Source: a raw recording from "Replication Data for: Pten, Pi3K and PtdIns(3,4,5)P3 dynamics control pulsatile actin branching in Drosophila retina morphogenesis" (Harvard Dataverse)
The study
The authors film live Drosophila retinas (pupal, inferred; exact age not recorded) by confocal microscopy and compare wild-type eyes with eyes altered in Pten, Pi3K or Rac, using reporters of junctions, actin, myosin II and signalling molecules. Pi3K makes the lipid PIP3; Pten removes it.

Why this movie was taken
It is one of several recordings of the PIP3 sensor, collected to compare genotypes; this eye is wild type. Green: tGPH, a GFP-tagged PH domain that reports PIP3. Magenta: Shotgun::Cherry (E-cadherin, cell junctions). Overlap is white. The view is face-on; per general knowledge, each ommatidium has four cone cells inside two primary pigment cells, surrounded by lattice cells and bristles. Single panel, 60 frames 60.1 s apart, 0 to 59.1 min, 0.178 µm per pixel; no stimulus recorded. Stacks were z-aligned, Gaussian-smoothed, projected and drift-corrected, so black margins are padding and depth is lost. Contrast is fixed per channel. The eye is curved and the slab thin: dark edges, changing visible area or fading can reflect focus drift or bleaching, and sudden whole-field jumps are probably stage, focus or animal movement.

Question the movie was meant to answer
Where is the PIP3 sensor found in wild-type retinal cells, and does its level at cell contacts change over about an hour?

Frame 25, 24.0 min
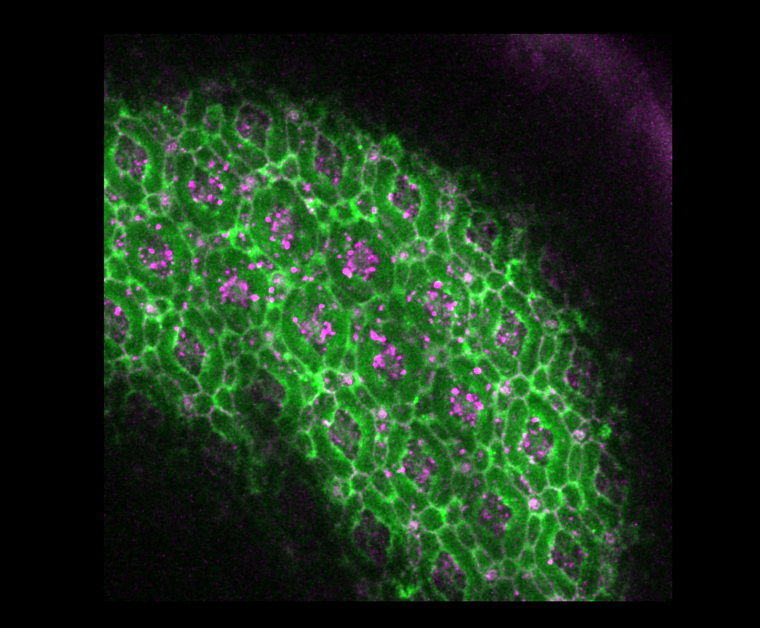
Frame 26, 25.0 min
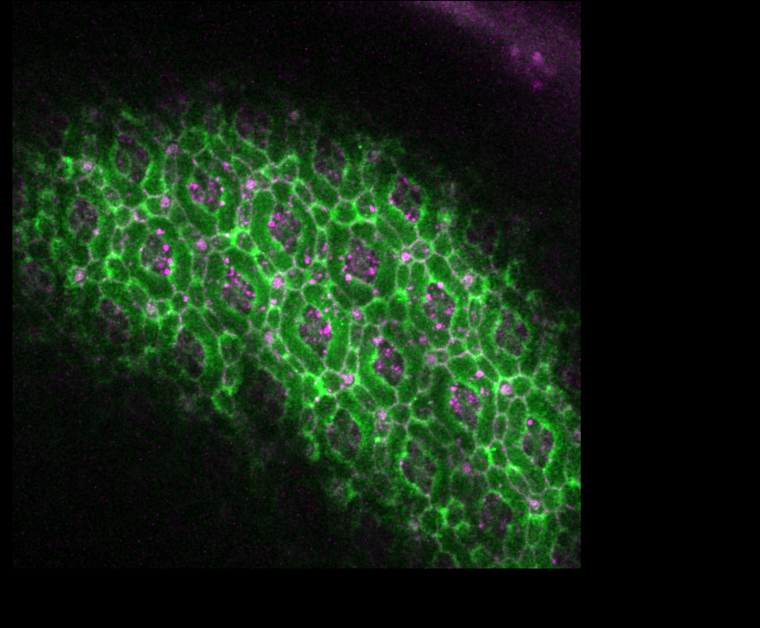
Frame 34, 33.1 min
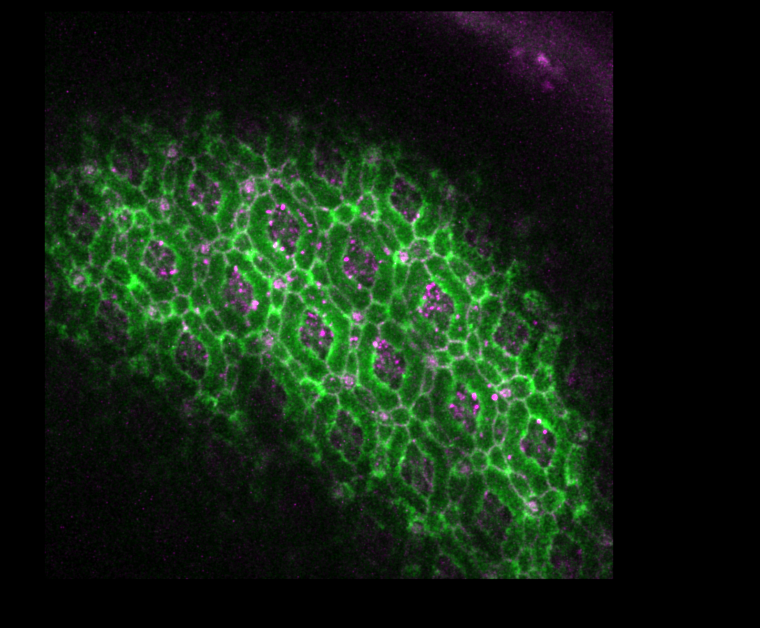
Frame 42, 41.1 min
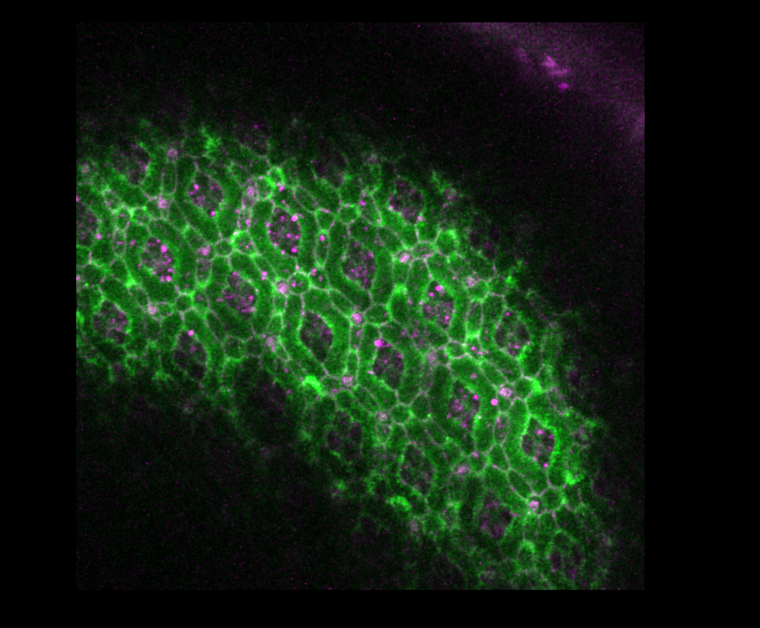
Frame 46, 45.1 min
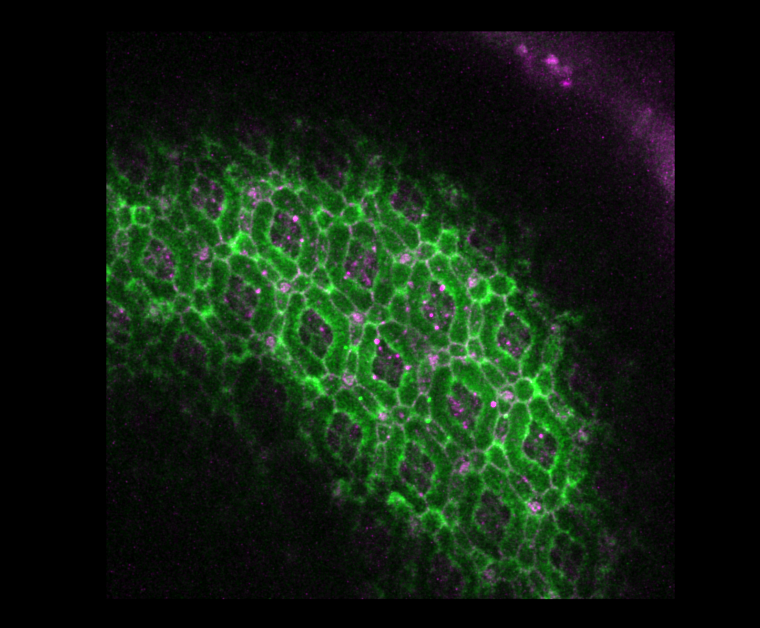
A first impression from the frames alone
PIP3 enrichment seems to alternate between two ends of the same short lattice stretch. In the frames, this stretch has two neighbouring positions where tGPH gathers. Both are marked at 23 min. The end nearer the upper flank dominates at 25 min, the other end at 30 to 32, the first again at 43 to 50, and the second at 52 to 55, with a weaker patch there at 59. The notes treat these as one recurring corner, or as separate patches. If the two ends take turns, opposite vertices of one contact or one small cell may compete for PI3K activity or for a shared sensor and lipid pool, as front-rear PIP3 switching does in migrating cells. That link is inference. I judged the positions by eye in drift-corrected contact sheets, and membrane tilt could exchange brightness between the ends.

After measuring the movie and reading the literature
Two PIP3 spots flicker; alternation likely chance
In one small cell of a living fly retina, two bright spots of a PIP3 sensor on opposite sides rise and fall together early on and trade places only in the last twenty minutes, and such stretches of trading places turned up almost as often between distant, unrelated spots.

The first reader saw the PIP3 sensor tGPH take turns at two ends of a short lattice stretch. The main checks that would settle the cause (contact segmentation, full-depth stacks, a neutral membrane marker) could not be run here. What can be tested is whether the alternation is there and whether it is unusual.

Matching the listed times leads to one small round lattice cell on the left of the crown, with a crescent on its upper-left edge (A) and a bright vertex at its lower right (B), about 4.3 um apart. During the first 25 frames A and B vary together (detrended r about +0.7). Both are bright at 22-25 min, both dimmer at 27-28, both back at 30-31, both high at 34-37. The claimed lead of A at 25 min is absent (1.61 against 1.56) and coincides with a field jump. B does lead at 32-33 min. The later exchange is seen: A is brighter at 41-45 and 48-50 min, then between 51 and 53 min A dims while B brightens and stays ahead to 59. In all, both are high in 19 of 60 frames and only one is high in 22.

For frames 27-60 the correlation is -0.53 (p 0.019), but -0.16 over the hour (p 0.19), and the window was picked afterwards. This pair is among the 4 most negative of 75 neighbours in that window. Yet over the whole movie 22 of 71 neighbour pairs contain an equally antiphase twenty-minute stretch, 31.0% against 30.5% of distant pairs; in the other wild type, 13 of 42, 31.0% against 29.2%. Against this reading, in main frames 27-60 alone near pairs reach 22.7% and far pairs 14.0%, and opposite poles of cell-like discs are slightly negative (-0.044), though not in the other wild type (-0.005).

Could the images produce it? Partly. They are smoothed, drift-corrected projections. Tissue beside A darkens from 115 to 70 late on and beside B only from 131 to 114; E-cadherin follows tGPH at A; and the tGPH/E-cadherin ratio is only weakly antiphase (-0.20). But dividing by each spot's own background leaves -0.42. Clipping flattens the joint bright phases.

The best account (inference) is that these corners brighten largely independently and two of many drifted out of phase. Competition for PI3K or lipid is untested and poorly supported. The nearest paper opened (PMC6203803) shows PIP3 and PTEN excluding each other in Dictyostelium; PTEN was not imaged here. The source paper was not found; its title names PIP3 dynamics and pulsatile actin. Nothing new is established beyond one episode in one cell.

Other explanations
(1) Tilt or focus drift moving brightness across the cell: sole cause about 10%, contributor to late B dominance about 50%. For: background beside A falls from 115 to 70 between 40 and 59 min, beside B only 131 to 114; the background ratio correlates 0.36 with the spot ratio; E-cadherin at A follows tGPH at A, r 0.62; the tGPH/E-cadherin ratio weakens the antiphase to -0.20 (frames 27-60) and -0.30 (41-60). Against: A-B stays at -0.42 after each spot is divided by its own background; E-cadherin at A and B is not anticorrelated over frames 27-60 (0.08; raw -0.30 in frames 41-60); no brightness jump above 6% at 51-53 min.
(2) Contacts around the cell expanding and shrinking out of step, each with its own PIP3 pulse: about 13%. Untested; compatible with 'pulsatile' in the source title.
(3) Competition between the two sides for PI3K, lipid or sensor: about 7%. Against: positive correlation in frames 1-25, both high in 19 of 60 frames.

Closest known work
PMC6203803 (passages opened), the nearest opened: PIP3 and PTEN exclude each other on the membrane of Dictyostelium, giving bistable PIP3-rich and PTEN-rich states. Same: local PIP3-rich membrane domains. Differs: single motile cell, PTEN imaged; here two corners of an epithelial lattice, no PTEN signal, often bright together. What is left as new: nothing established, only one late antiphase episode at one cell.
PMC6432713 (passages opened): excitable Ras and PIP3 domains and travelling waves in Dictyostelium. Same: transient PIP3 domains. Differs in the same ways; no travelling wave between A and B was evident by eye in the perimeter kymograph.
PMC3199247 (not opened, abstract): PIP3 at front and PTEN at tail.
PMC6894751 (not opened, abstract): Sidekick at tricellular adherens junctions in Drosophila epithelia; concerns the place, not PIP3.
PMC9089454 (opened, no match to the words retina, Del Signore or puls).

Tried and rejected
Runs that failed: one on the other movies returned nothing, redone at half size; one stopped with a memory error after the main movie and other wild type.
Other genotypes: pten3 movie 1 neighbours correlate positively (r 0.28, above shuffled; field or focus changes present; 0 of 66 below -0.5); pten3 movie 4 r 0.026; Rac1 Rac2 r -0.061. In Rac1 Rac2, 17 of 60 near pairs are at or below -0.5, exactly the shuffled 97.5% limit (0.283), but 14 of 60 are at or above +0.5 and 18.4% of far pairs are also at or below -0.5, so broad drift is likely (inference).
Isolated negative bins by distance, not corrected for many bins: main frames 1-25 at 5-6 um -0.130 +/- 0.055; main frames 27-60 at 4-5 um -0.112 +/- 0.065; other wild type frames 1-34 at 5-6 um -0.135 +/- 0.055 and at 2-3 um -0.40 (2 pairs); main frames 41-60 at 4-5 um, 27% of 37 pairs below -0.5. Bins in other windows are near zero or positive.
The red channel as control shows no negative neighbour correlation. The 'round cells' of a check include cone and pigment cells, so that test is impure; the target ranks 20th of 117 there. Planted antiphase was recovered in main only.

